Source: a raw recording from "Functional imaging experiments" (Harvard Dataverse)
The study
27 tethered adult female Drosophila, each with one mushroom body output neuron type labelled (MBON03, MBON04 or MBON22), were imaged by two-photon microscopy on an air-supported ball in five 5-min trials: alone, second fly out of sight in a waiting room, second fly just let in, and 1 h and 2 h later. The collection was made to record the neurons' activity across these social conditions; the alone trial is each fly's control.

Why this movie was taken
It is trial 4 of 5 for one MBON22 (MBON-calyx) fly, inferred from its label to be group-housed, 1 h after a second fly entered and still together. Three panels show one field of neurites: top, green, GCaMP6s (calcium); middle, GCaMP6s dF/F, black (0 or less) to pale yellow (1.5 or more), F0 being each pixel's 20th percentile; bottom, magenta, tdTomato, calcium-insensitive structural marker. Single plane, 0.386 µm/pixel, 300 frames 1.00 s apart, each the mean of 8 raw frames, aligned on tdTomato and smoothed. No timed stimulus; walking and encounters are not shown. Focal drift, deformation and bleaching are uncorrected, so changes shared with tdTomato may not be calcium. The authors excluded the first minute (possible laser-onset effect).

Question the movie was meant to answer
Does calcium in MBON22 neurites change during this trial, when and where, and does tdTomato change with it?

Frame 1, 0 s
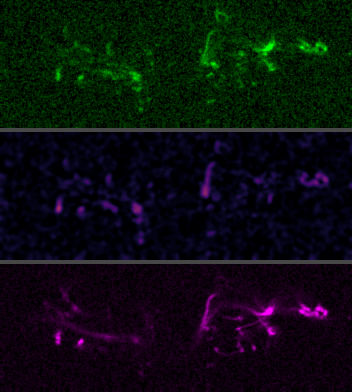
MBON22 is the mushroom body output neuron of the calyx. Its dendrites lie in the calyx, where Kenyon cells receive olfactory input from projection neurons, and also in the pedunculus and lateral horn, while its terminals reach the crepine of both hemispheres (PMC4273437). In spiking or strongly driven neurites, calcium enters through voltage-gated channels, and GCaMP6s binds it and brightens, reporting activity slowly over about a second or more. Here the fly has shared the arena with a companion for an hour, and the trial asks whether this neuron's calcium fluctuates in that setting.

The single plane cuts through separate stretches of the arbor in two groups, possibly the two hemispheres: slender processes, varicosity-like swellings and a looped terminal-like cluster. If the gap between them is the midline, this is probably the neuron's axonal side rather than its calyx dendrites. tdTomato marks most of them, so they are real neurites. GCaMP6s is modestly above each pixel's own low baseline in several places, including the base of the straight process, the looped cluster and scattered swellings in the other group. That alone does not show activity, because the baseline of a spot also depends on how often it is in focus. The brightest branch point is barely raised, so its strong GCaMP6s signal mostly reflects how much labelled neurite lies there, as its bright tdTomato suggests. This first minute may also carry a laser-onset response.

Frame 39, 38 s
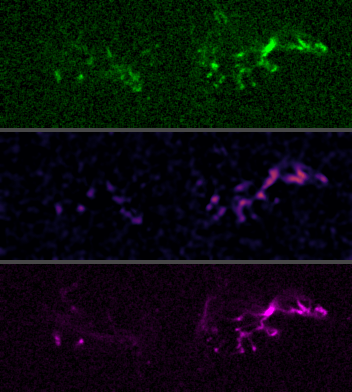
The main event is the brain moving again and again through the focal plane, not a demonstrable calcium burst. Long smooth neurites surge into view in both groups at 8, 13, 22 and 35 s, with smaller excursions between, and dF/F rises to the top of its range along them, but calcium-insensitive tdTomato brightens along the same paths. Between visits, and at 38 s, the plane cuts the thick branch point, its beaded side branches and the lateral cluster instead, again with matching tdTomato. Each visit lasts only a few seconds and the brain then returns, so the fly's own walking, posture or muscle contraction is a likelier cause than slow stage drift.

One early change is not explained by depth. In the first three seconds GCaMP6s is about a fifth weaker than tdTomato at the same depth predicts, in both groups, and it catches up by roughly 6 to 9 s. The same early deficit opens some other trials of this fly, so it is probably a response to the start of laser scanning rather than anything social.

At 13 and 22 s the neurites of the two groups curve toward each other with a faint tdTomato bridge, which strengthens the two-hemisphere reading. A few swellings near the base of the straight process remain GCaMP6s-bright with little tdTomato, so calcium there is undecided.

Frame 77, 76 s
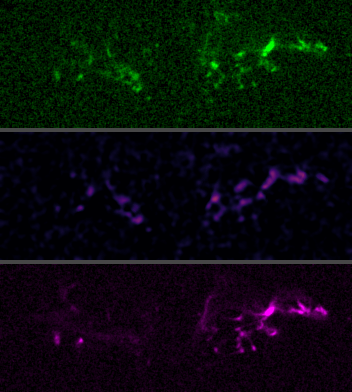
The brain keeps making excursions through the focal plane, so most of the apparent activity is again movement. The long neurites and straight process reappear in both groups around 45, 52 and 66 s, in GCaMP6s and tdTomato alike. Between these visits the branch point and beaded side branches return, and at 57 and 68 s the plane sinks further, to a fan of thin branches beyond the branch point. The excursions are irregular, a few seconds apart and a few seconds long, as bouts of movement by the fly would produce.

From 68 to 76 s dF/F falls modestly in the branch point and lateral branches, but tdTomato shows the fan leaving the plane over the same seconds, so a change of depth is enough and a fall in calcium is not shown. The GCaMP6s-rich, tdTomato-poor swellings beside the straight process vanish and return with the plane. Their raised dF/F therefore need not mean activity; uneven reporter distribution probably explains the mismatch.

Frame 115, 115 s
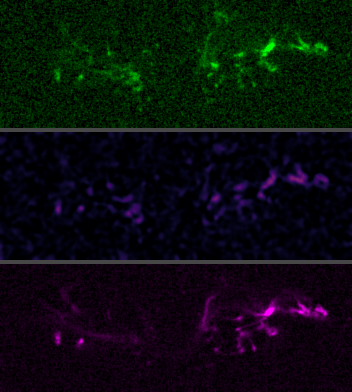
MBON22's calcium shows no rise here that survives comparison at the same depth; brain movement still dominates. The brain brings the long neurites and straight process into focus at about 82, 91 and 109 s, with tdTomato following each time, and at 90-91 s a commissure linking the two groups flashes through the plane in both reporters. Between these visits the plane sinks to the deep fan of branches, at 96, 102, 107 and 113 s. At 96 and 102 s dF/F in the branch point and fan is well above that at 76 s, but the fan's tdTomato is half again as bright, so these are deeper cuts rather than a stronger neuron. At 109 s the straight process and the other group's long neurite exceed their 89 s dF/F, and their tdTomato has risen by a quarter or more.

By 115 s dF/F is lower in the branch point and fan because the brain has moved back toward the straight process. Measured against tdTomato at equal depth, GCaMP6s is about a tenth low at 91-96 s and level again by 97-110 s, a wobble close to the scatter. Any brief depolarisation in this interval was too small to separate from movement.

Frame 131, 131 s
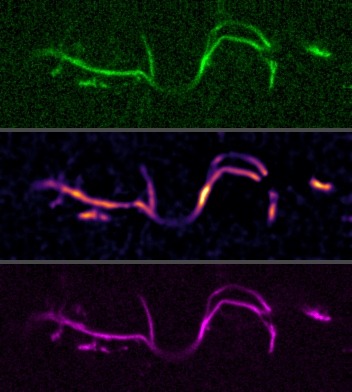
The brain is flipping between two depths, so the striking rise in dF/F by 131 s is still mostly movement. The branch-point plane holds from 115 to 120 s, the long neurites appear at 123 s, the branch point is back at 126-128 s, and the neurites return at 131 s. tdTomato follows each switch. Such repeatable jumps within about 3 s suggest that the fly alternates between postures or bouts of movement. These pixels have a low F0, probably because the neurites are usually out of plane, which inflates their dF/F. A continuous arc now joins the two groups at the midline, strongly supporting a commissural neurite and the two-hemisphere reading.

Within the branch-point plane, dF/F falls from 118-120 s to 126-128 s, notably in the tdTomato-poor swellings of the other group, while tdTomato elsewhere barely changes. A small calcium decline is possible, but so is a slight focus difference. The long neurites exceed their 123 s dF/F at 131 s, but tdTomato is brighter too, while the arc dims in both channels, so added calcium is not shown.

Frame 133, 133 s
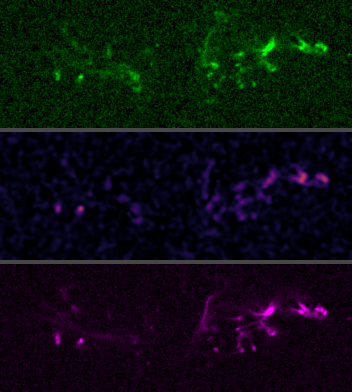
The brain has dropped back to the branch-point depth, most of the way within one second, so the collapse of dF/F is loss of the long neurites from the plane rather than the neuron falling silent. By 132 s the midline arc is gone and the long neurites are faint in both GCaMP6s and tdTomato, while the branch point and lateral cluster have appeared. By 133 s only traces of the long neurites remain. GCaMP6s usually releases calcium too slowly for a near-maximal signal to vanish this fast, and calcium clearance would not dim tdTomato. A quick postural or muscular movement by the fly is the likeliest cause.

From 132 to 133 s, dF/F rises modestly in the lateral cluster and branch point, but tdTomato also strengthens slightly in places. A small calcium rise is possible, though the brain may simply still be settling into this plane. The tdTomato-poor swellings of the other group return with only weak dF/F, again pointing to uneven reporter distribution.

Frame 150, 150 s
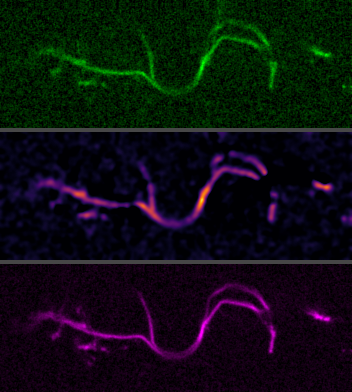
MBON22 may raise its calcium modestly for about three seconds at 134-136 s, although the brain is again passing through several depths. From 133 to 134 s the brain drops to the deeper branch-point depth, and tdTomato shows that most of the jump in dF/F is focus. Yet the beaded branches reach dF/F near 0.5 at 134-135 s and only about 0.4 at 142 and 147 s, with tdTomato there unchanged, and the branch point falls from 0.49 to 0.34 although its tdTomato slightly strengthens. Compared with matching planes, the early excess is about a fifth in the fan, the beaded branches and two spots in the other hemisphere, and almost absent in the tdTomato-poor swellings. A brief calcium rise with decay over seconds would fit, but it begins during a depth jump, so it remains a candidate.

Elsewhere the signal tracks which section of the arbor is cut. At 133 and 139 s, similar planes give nearly the same dF/F in the branch point and cluster. At 141 and 147 s, as at 134 s, branch and fan dF/F rises as the straight process leaves tdTomato. At 144 s long neurites and branch point share the plane, so the two depths I described at 131 s are better seen as points in a wider range.

By 150 s the commissural arc and its forked continuation are sharp in tdTomato too, so their high dF/F mostly reflects focus, probably shifted by the fly's own movements.

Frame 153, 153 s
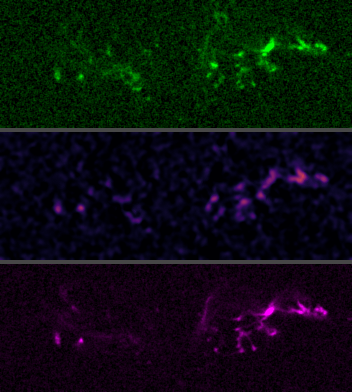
MBON22's brain sweeps through the focal plane again, so the long neurites lose dF/F because they move out of focus, with no sign that calcium drops along the arbor. The commissural arc is nearly gone within a second. The forked continuation and the other group's long neurite fade more gradually, and by 153 s only faint traces remain in tdTomato. The branch point is back by 151 s and its beaded branches sharpen after it. This order suggests that the arc and branch point lie near opposite ends of the sampled depth range, with the straight process between them.

From 152 to 153 s, dF/F rises in the branch point, beaded branches and swellings near the base of the straight process. The straight process dims and the lateral cluster changes shape in tdTomato, showing that the plane is still moving. This repeats the pattern at 141 and 147 s, so depth is the simplest explanation, although a small calcium rise during the fly's probable movement remains possible.

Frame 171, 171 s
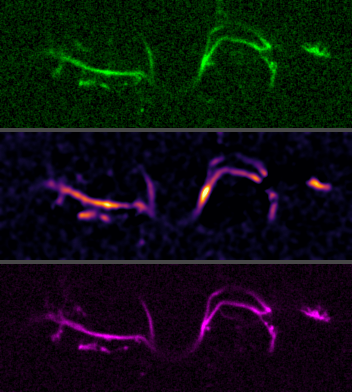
MBON22's brain keeps changing depth, so the surge in dF/F by 171 s again mainly reports long neurites entering focus. The branch-point plane alternates with an intermediate plane at 156 and 162 s, returns at 165-168 s, and gives way to the neurite plane by 171 s, with tdTomato following throughout. The fly's own movement remains the likeliest cause.

The apparent gap in dF/F at 171 s, where two neurites converge near the branch point, is not a silent segment. GCaMP6s and tdTomato run through it, but the thick branch point usually fills those pixels and probably raises their F0. The convergence also suggests that the straight process and branch point belong to one continuous arbor.

The branch point and beaded branches lose a little dF/F from 165 to 168 s, with little tdTomato change in the branch point. A small calcium decline is possible, but the fading straight process points to a slight depth shift. No clear neuron-wide calcium event emerges.

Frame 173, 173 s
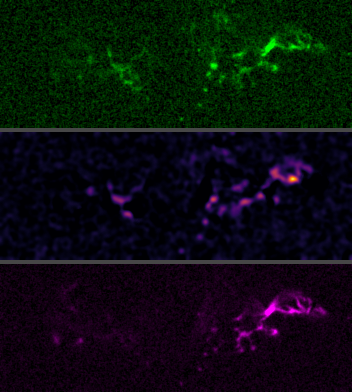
MBON22's brain drops through the focal plane again, from the long-neurite depth past the usual branch-point depth, so the neurites lose dF/F by leaving focus rather than by falling silent. At 172 s the branch point and lateral cluster are already bright in tdTomato, with the straight process only faint, yet dF/F is low almost everywhere. Calcium there is probably near its usual level, because this depth is sampled often and helps set F0.

By 173 s the straight process is gone and the lateral cluster has given way to a fan of thin branches beyond the branch point. Their dF/F rises within a second, but tdTomato lights up the same branches, so depth is the simplest cause; a small calcium rise could hide within it.

In the other hemisphere, a branched, beaded process returns in GCaMP6s with almost no tdTomato. Uneven reporter expression still fits, but without a structural signal its calcium remains undecided.

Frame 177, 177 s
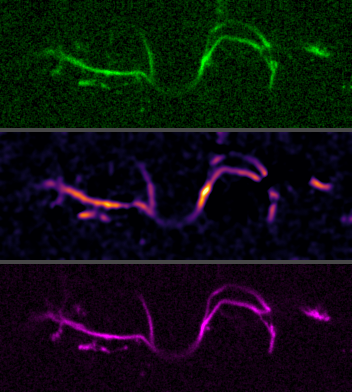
MBON22's arbor is carried back from the deeper branch-point planes to the long-neurite plane, so the near-maximal dF/F at 177 s again mainly reports neurites entering focus. The brain rests at 173-174 s: the fan of thin branches keeps nearly the same dF/F and tdTomato pattern. By 175 s, dF/F falls in the fan and branch point as tdTomato reshapes the fan and the straight process faintly appears. The branch point itself stays bright in tdTomato, so a small calcium decline is possible, but the low dF/F resembles 172 s, as a depth effect would predict.

The straight process and lateral cluster sharpen by 176 s, and the commissural arc follows by 177 s. This roughly reverses the 171-173 s descent and supports the proposed depth order. Both hemispheres' neurites gain GCaMP6s from 176 to 177 s, but tdTomato rises with them, so no added calcium is demonstrated. The fly's own movement probably still drives these shifts.

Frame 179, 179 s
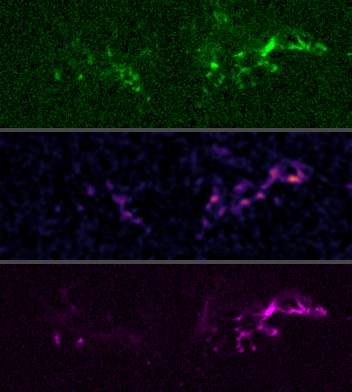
MBON22's arbor is carried back to the branch-point depth within two seconds, so the second collapse of dF/F in the long neurites again reflects lost focus. At 178 s the commissural arc has already gone, the forked neurite and the other hemisphere's long neurite are dimming, and fine side branches are emerging, all in tdTomato too. By 179 s the branch point, its fan and beaded branches dominate both channels. Their moderate dF/F is what this depth usually gives, so no added calcium is shown.

At 178 s two spots on the other hemisphere's long neurite keep high dF/F while the rest fades, with little matching tdTomato. Local calcium is possible, but tdTomato-poor beaded processes fill this region by 179 s and were probably just entering focus. Similar swellings lie near the straight process, so the mismatch occurs in both hemispheres. That suggests a systematic difference, perhaps in how the two reporters reach these varicosities, rather than chance uneven expression.

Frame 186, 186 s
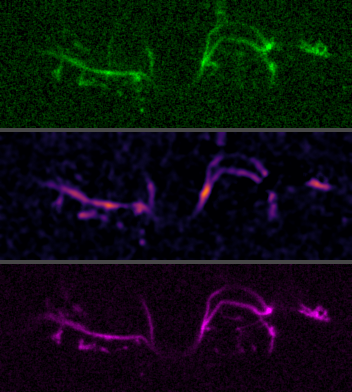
MBON22's calcium shows no sustained rise while the arbor rests at the branch-point depth from 179 to 184 s; if anything it eases. The branch point, fan and beaded branches keep much the same tdTomato pattern, and their dF/F ends lower at 184 s as the fan dims and the straight process begins to strengthen in tdTomato. Depth accounts for most of this, but GCaMP6s also runs about a tenth below what the same depth gave earlier, a small decline near the limit of the comparison. The tdTomato-poor swellings also stay moderately bright for these seconds, so a lasting reporter mismatch fits them better than brief calcium transients.

By 185 s the brain has jumped to the long-neurite depth, probably through the fly's movement, and tdTomato shows the same switch. From 185 to 186 s, dF/F rises in both hemispheres' long neurites and the lateral cluster. Along the long neurites tdTomato climbs by a fifth to a third in the same second while fine side branches fade, so the plane is still settling. Allowing for that, GCaMP6s at 185-186 s is not above its usual level for this depth, and no shared calcium rise is needed.

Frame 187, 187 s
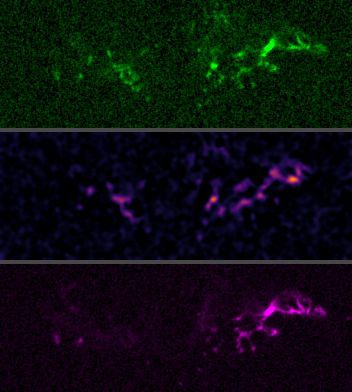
MBON22's arbor jumps from the long-neurite depth to the deeper branch-point depth within one second, so the long neurites lose dF/F by leaving focus, not by falling silent. In tdTomato as well, the straight process, its arching continuation and the other hemisphere's long neurite are reduced to haze, and the lateral cluster gives way to the thick branch point with its fan and beaded side branches. Almost no trace of the earlier plane remains, so the move was probably abrupt, as a muscle contraction or postural shift by the fly would produce.

The fan's raised dF/F accompanies its return in tdTomato and needs no added calcium.

In the other hemisphere, the beaded process again has raised dF/F with almost no tdTomato, while two nearby spots show tdTomato but little dF/F. The reporters' ratio therefore seems to differ between neighbouring processes, although local calcium differences could contribute.

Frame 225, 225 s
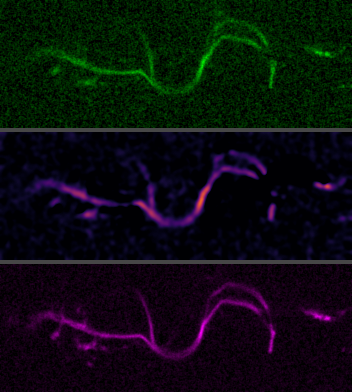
MBON22's calcium probably eases while the brain is held still, and is clearly low afterwards. The arbor stays at the deep branch-point depth from 187 to 210 s, the longest hold so far, which suggests that the fly paused whatever movement usually shifts its brain. Within the first several seconds GCaMP6s drops about 15% in the beaded branches and 7% in the branch point, while their tdTomato holds or slightly rises. The beaded swellings near the straight process stay level or brighten a little, so the decline is not uniform. The creeping dF/F at one fan spot comes as the fan brightens and reshapes in tdTomato.

At 212 s the brain visits an intermediate plane that closely matches 31, 99 and 152 s in tdTomato, yet the lateral cluster's GCaMP6s is about a third lower, far more than its tdTomato. From 211 to 217 s most branches in both hemispheres run roughly a quarter below what the same depth gave earlier. Bleaching fits poorly, because tdTomato loses much less and the cluster was largely out of focus during the hold. A fall in calcium, perhaps from reduced tonic drive, is the likeliest reading, with its cause unrecorded.

The brain reaches the commissural depth at 217-220 s, falls back to the branch point at 222 s and returns by 225 s. A continuous commissure then links both hemispheres, and two neurites leave it on each side, so it may contain paired fibres, perhaps one from each side's neuron. The higher dF/F along the long neurites at 225 s than at 219 s follows their tdTomato.

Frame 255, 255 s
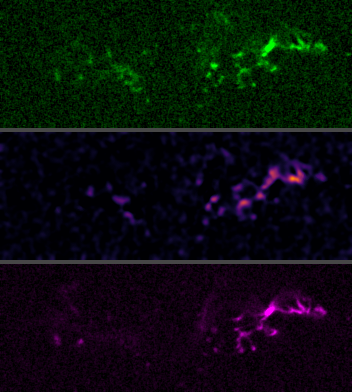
MBON22's calcium stays low until about 245 s and then recovers, although changes of depth still cause the largest swings. At 236 and 251 s the arbor is cut at nearly the same depth and tdTomato matches closely, yet at 251 s dF/F is higher in the lateral cluster (0.38 against 0.26), the branch point (0.15 against 0.06) and the straight process (0.42 against 0.36). Compared with the same depths before the long hold, GCaMP6s runs about 13% low from 220 to 246 s and is level or slightly above from 247 to 255 s, in both hemispheres. The dimness of the intermediate depth at 230 and 245 s therefore probably reflects low calcium as well as focus. A change over many seconds suggests a shift in tonic drive or neuromodulation more than a single burst, but nothing recorded here shows what drives it.

The commissural planes at 225 and 235 s have similar dF/F, as expected if both fall in the low period. At 240 s commissure and branch point appear together, but the brain is jumping between their depths at that moment, so the averaged second probably blends the two and says little about how the arbor connects.

At 248-250 s the long neurites are in focus and by 255 s the fan and beaded branches have replaced them, with tdTomato following; these large dF/F changes are mainly depth.

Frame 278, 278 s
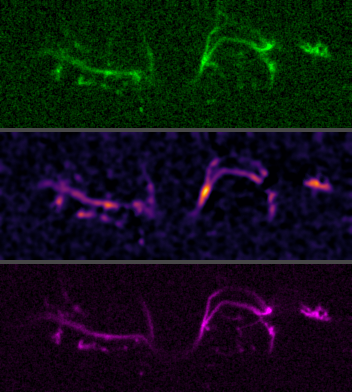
MBON22's calcium is highest at about 259-266 s, the clearest calcium-like change of the trial so far. At matched depth GCaMP6s runs about a fifth above its level before the long hold in the straight process, branch point, beaded branches, lateral cluster and the other hemisphere's long neurite and spots, while tdTomato there is slightly lower. The plane at 265 s closely matches 212 s in tdTomato, yet the lateral cluster's GCaMP6s is nearly twice as bright, with tdTomato only about a tenth brighter. The excess falls to about 8% by 267-280 s. Such a slow, arbor-wide rise and partial decline suggests a change in tonic activity or modulation rather than one burst. Whether walking, arousal or the companion drove it is not recorded.

Depth still sets what is seen. The straight process and looped lateral cluster enter focus at 257-259 s, the straight process fades by 267 s, and by 278 s both limbs of the arch and a faint commissure are in plane, with tdTomato following. Light outside the neurites also rises in both reporters from about 270 s, so part of the later dF/F is not neuronal. At 270 and 274 s tdTomato matches closely and the lateral cluster keeps similar dF/F, suggesting steady calcium there.

In the other hemisphere, two tdTomato-positive spots gain dF/F between 255 and 259 s, mostly because they come into focus, but they also share the calcium-like excess. Their low dF/F at 187 s was therefore poor evidence for a fixed reporter ratio.

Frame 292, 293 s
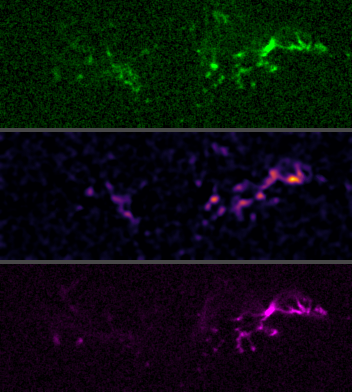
MBON22's calcium looks steady across this interval, because its arbor passes through the same series of depths twice and gives nearly the same signal each time. From the commissural side, the brain sinks to the branch-point depth at 280 s and the deep fan at 284 s. It is back at the dim intermediate depth by 286 s, then sinks again through 288 and 291 s to the fan at 293 s. tdTomato at 291 s matches 280 s, and 293 s matches 284 s, with similar dF/F along the branches. The fly's movement probably drives both passes. One swelling near the straight process is slightly brighter at 293 s than at 284 s, too little to establish local calcium entry.

In the other hemisphere, the two tdTomato-positive spots lose dF/F at both deep visits and regain it between them. This strengthens the focus explanation for their low dF/F at 187 s. The raised dF/F outside the neurites persists to 284 s but has dropped by 286 s, supporting a non-neuronal contribution.

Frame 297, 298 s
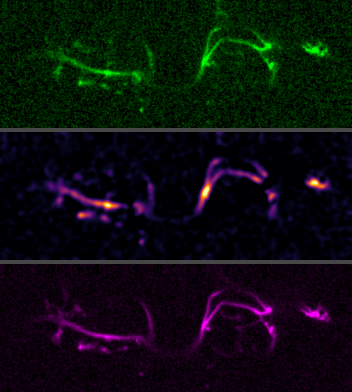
MBON22's arbor rises from the deep fan to the commissural depth, so the late surge in dF/F mainly reports long neurites entering focus. The fan is nearly unchanged in tdTomato from 293 to 295 s, while dF/F eases in the beaded swellings near the straight process. A small calcium decline is possible, but a slight depth shift could do the same. The straight process appears by 296 s, the other hemisphere's long neurite by 297 s, and the sharp arch with a faint commissure by 298 s, all in tdTomato too. The fly's movement probably drives this ascent.

The lateral cluster gains dF/F from 297 to 298 s with little obvious tdTomato brightening, yet its outline changes, so added calcium remains unproven. Both limbs of the arch again meet at the branch point in tdTomato, supporting one continuous arbor.

Compared at equal depth, GCaMP6s here is only slightly above its level before the long hold and below its 259-266 s peak, so the slow calcium-like rise has largely subsided. No new transient stands out from the movement, and nothing here says what the companion contributes.

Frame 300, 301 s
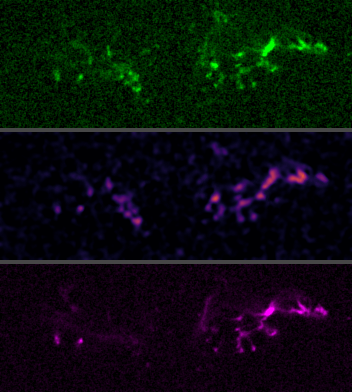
MBON22's arbor first settles at the commissural depth, then sinks to the branch-point depth, so the closing collapse of dF/F is again mainly lost focus. At 299 s the commissure sharpens and joins both hemispheres in both reporters, and dF/F rises along the long neurites as their tdTomato sharpens. By 300 s the brain has dropped to the intermediate depth, probably through the fly's movement, and by 301 s the branch point and beaded branches dominate, with moderate dF/F.

In the other hemisphere, GCaMP6s-rich, tdTomato-poor swellings near the midline give way to smooth neurite at 299 s and reappear at 300-301 s, tying their signal to depth. The two tdTomato-positive spots lose dF/F from 300 to 301 s, and the larger one's tdTomato falls by more than a third with it, so focus explains their change, as at 293 s.

The trial ends with GCaMP6s somewhat above what the same depths gave before the long hold. No new event separates from movement in these last seconds, so the slow fall after 210 s and the rise to 259-266 s remain the only calcium-like changes that tdTomato does not follow for more than a few seconds.

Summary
MBON22 is known from other work to gather input in the calyx, pedunculus and lateral horn and to send terminals to the crepine of both hemispheres (PMC4273437). When it depolarises, calcium entry should brighten GCaMP6s but not tdTomato. In this movie, what changed most was which part of the arbor lay in focus. The brain made about 40 excursions, typically 6 s apart, between a plane with the thick branch point, beaded branches and deeper fan (133, 173, 301 s) and one with long neurites and a midline commissure (131, 177, 225, 299 s). It then held still at the deep plane from 187 to 210 s. The fly's own movement is the probable cause. Beneath this, a slower change affected GCaMP6s alone: it was low from about 211 to 246 s, peaked at 259-266 s and then partly subsided.

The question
Yes, modestly. The large dF/F rises along the long neurites (13, 131, 177, 225 s) and their collapses (133, 179, 187, 301 s) have tdTomato counterparts, so they mainly report movement. Comparing frames cut at the same depth removes most of this. GCaMP6s then runs about a quarter low at 211-217 s and 13% low until 246 s, recovers, and stands about a fifth high at 259-266 s, in most branches of both hemispheres, while tdTomato changes by only a few per cent. The pair 212 and 265 s shows it best. Calcium is the likeliest cause. A smaller, briefer rise at 134-136 s is a candidate; the apparent ones at 96-109 and 185-186 s are explained by depth. GCaMP6s was also a fifth low in the first three seconds, probably a laser-onset effect, since some other trials of this fly open the same way. Slow swings of similar size occur when this fly is alone or its companion is out of sight, so no social effect is shown.

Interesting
First, calcium fell in and after the longest still period and recovered once movement resumed. It may follow the fly's arousal or locomotion, but this happened once. Aligning it with ball and leg tracking would test the link, and volumetric imaging with tdTomato registration would remove the depth problem.

Second, swellings in both hemispheres are GCaMP6s-rich but tdTomato-poor (133, 301 s), and those near the straight process are so in this fly's alone and 2 h trials too. A lasting difference in reporter targeting, resting calcium or labelled cell fits better than a transient. They also took little part in the 211-217 s fall, so they may belong to another compartment or cell. Z-stacks with GCaMP6s made calcium-saturated, plus a presynaptic marker, would separate these.

Third, a commissure joins the hemispheres, and two neurites leave it on each side (177, 225 s). This agrees with the known bilateral axon. That the fibres are paired, one from each side's MBON22, is a guess that single-cell labelling or connectome tracing would test.

